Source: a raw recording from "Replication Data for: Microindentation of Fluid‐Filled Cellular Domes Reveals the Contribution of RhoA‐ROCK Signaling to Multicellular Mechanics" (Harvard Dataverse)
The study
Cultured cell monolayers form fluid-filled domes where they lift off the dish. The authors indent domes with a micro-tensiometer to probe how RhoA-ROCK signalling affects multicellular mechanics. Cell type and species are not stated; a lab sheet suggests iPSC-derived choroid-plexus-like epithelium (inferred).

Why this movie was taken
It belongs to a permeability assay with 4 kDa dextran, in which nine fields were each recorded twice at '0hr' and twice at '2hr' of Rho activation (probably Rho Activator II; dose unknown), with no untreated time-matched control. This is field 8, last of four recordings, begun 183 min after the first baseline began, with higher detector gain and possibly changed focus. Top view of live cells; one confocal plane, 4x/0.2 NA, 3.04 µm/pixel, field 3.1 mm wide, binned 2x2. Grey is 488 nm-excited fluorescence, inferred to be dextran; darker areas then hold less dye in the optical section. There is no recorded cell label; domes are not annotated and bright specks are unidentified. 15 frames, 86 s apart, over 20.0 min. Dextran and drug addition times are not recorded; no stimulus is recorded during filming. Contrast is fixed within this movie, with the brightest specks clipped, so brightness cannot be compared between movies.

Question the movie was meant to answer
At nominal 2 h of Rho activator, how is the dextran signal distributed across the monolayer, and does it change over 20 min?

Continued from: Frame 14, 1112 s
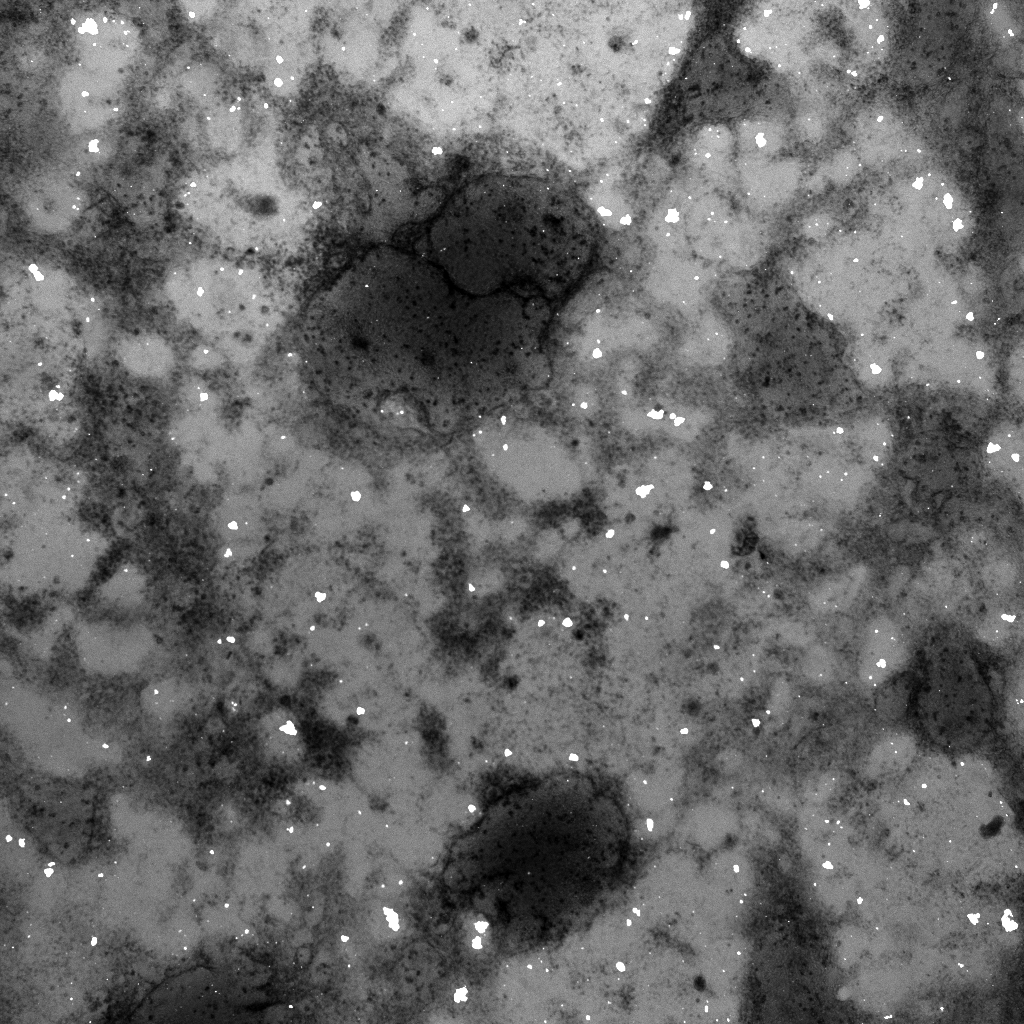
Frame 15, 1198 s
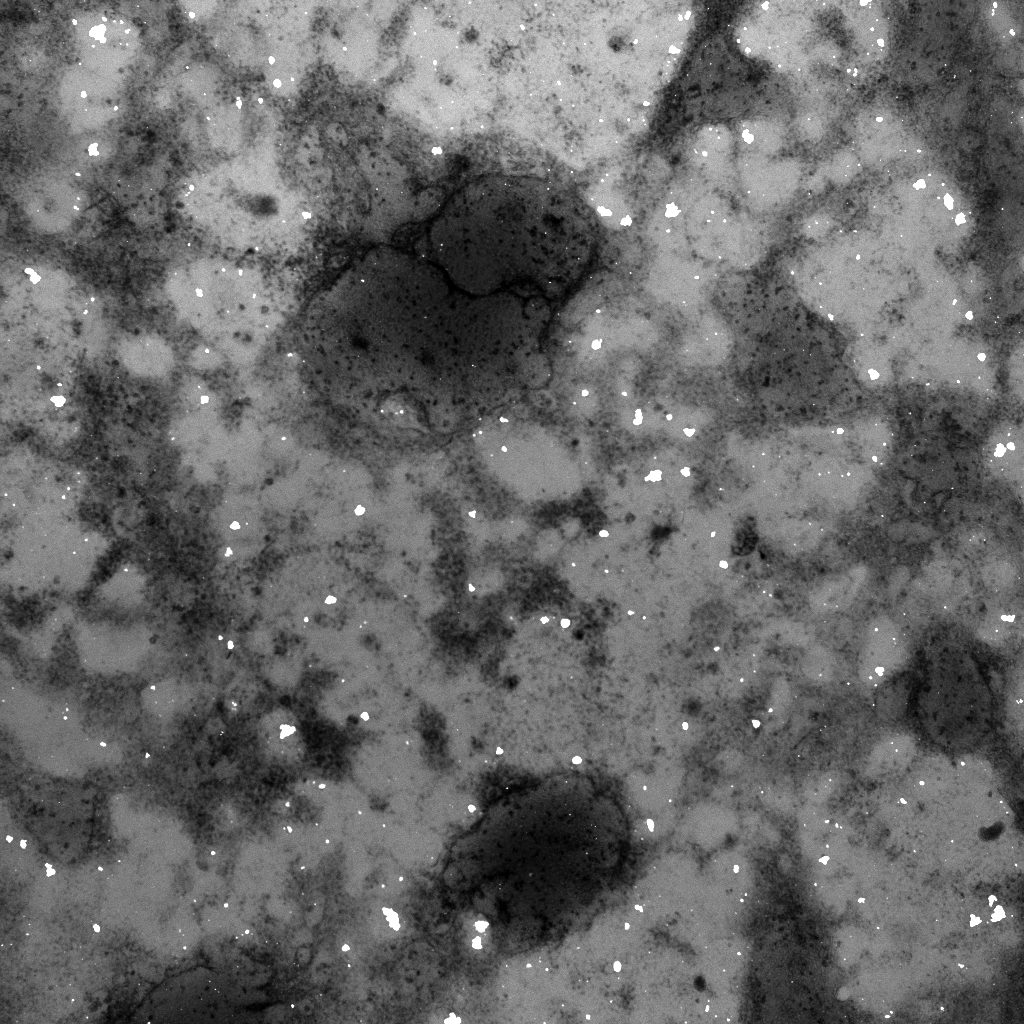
By the end of the 20 minutes, the epithelium has kept its dextran pattern without abruptly filling, deflating or contracting. The adjoining domes, their seam and the separate compartment remain dye-poor, with outlines and cell-sized dots fixed to within about 2 µm. Over the whole recording, though, the signal inside them has crept up by about 15–20% relative to the pools, against about 8–13% in other dye-poor tissue. Slow dextran entry could do this, but so could growing out-of-focus haze or detector background, and the rise is not confined to domes. Free 4 kDa dextran could have spread about 0.8 mm since the start, so freely open walls remain unlikely. Without an untreated control, neither the stability nor the slow rise can be credited to Rho.

Loose material still moves over the stationary sheet. Below and right of the adjoining pair, two neighbouring particles drift apart in opposite directions, while two others just below them halve their gap, from about 195 to 95 µm. Near the lower right edge, a clump moves roughly 45–50 µm and a piece separates from it. Separation and convergence so close together again suggest uneven local currents, with only weak sticking between particles.

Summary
Epithelial sheets form domes where trapped fluid lifts them. Tight junctions retain that fluid and slow dextran passing between cells. How fluid would gather under choroid-plexus-like cells, which normally secrete across their apical face [PMC8941821], is not shown. In intestinal epithelia, ROCK-driven contraction can loosen junctions [PMC7278945].

At 0 s, two adjoining dome-like compartments and a separate one were dye-poor, while dye-rich fluid interlocked with mottled tissue elsewhere. Through 342, 685, 1027 and 1198 s, their margins, the seam and the cell-sized dots held still to within about 2 µm, with no abrupt filling, collapse or contraction. Signal inside the domes nevertheless crept up by about 15–20% relative to the pools, and by about 8–13% in other dye-poor tissue. Free 4 kDa dextran could spread about 0.8 mm in 20 min, so wide-open walls are unlikely. Slow leakage and tissue displacing dye remain possible, and steady tension would be invisible.

Otherwise only loose material moved. Particles drifted at up to about 1.5 µm/s in differing directions and met or separated throughout, probably carried by weak currents above a stationary sheet.

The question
The movie answers it partly. At nominal 2 h, dextran signal is patchy: lowest in the three dome-like compartments, nearly as low in a smaller rounded area near the right edge, intermediate over mottled tissue, and highest in the pools between (0 s). This pattern persists to 1198 s. The only lasting change in it is the slow rise in dye-poor areas, clear by 513 s, without any sign of bleaching.

The movie does not show that Rho activation altered permeability. The first baseline recording of this field, begun 183 min earlier, already shows the same dye-poor compartments and a slow rise of about 3–8% in the domes over 9 min, against 6–9% here over a similar time. Another field at nominal 2 h rises too. There is no untreated time-matched control, and dye and drug addition times are unknown. Gain and possibly focus differ from baseline, so levels cannot be compared directly. One optical plane cannot separate dye exclusion from tissue height.

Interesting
1. The slow rise is proportionally largest in the domes but also occurs in ordinary dye-poor tissue. It may be dextran slowly entering, or growing haze or detector background. Confidence is high in the rise, low in its cause. A cell-free region, dye-free wells and a no-drug control would separate these.

2. The larger adjoining compartment is graded inside, least dye near the seam and more toward its lower margin, from 0 to 1198 s. This could be a curved roof within a thick optical section (more likely), or steady leakage at one edge. Confidence is high in the gradient, low in its cause. Z-stacks with a membrane label and local bleaching would test this.

3. Several smooth, rounded patches are dye-rich, including one just below the adjoining pair, which is present at baseline too. They could be cavities that already admitted dextran, or open hollows between folds. Confidence is low. Z-stacks, or adding a second-colour dextran during filming, would distinguish them.

4. A dye-poor clump near the right edge shifts early, then pivots almost in place through 1198 s. It may be cells partly shed yet still tethered; confidence is moderate in tethering, low in identity. Nuclear, viability and caspase labels, plus gentle flow, would test this.

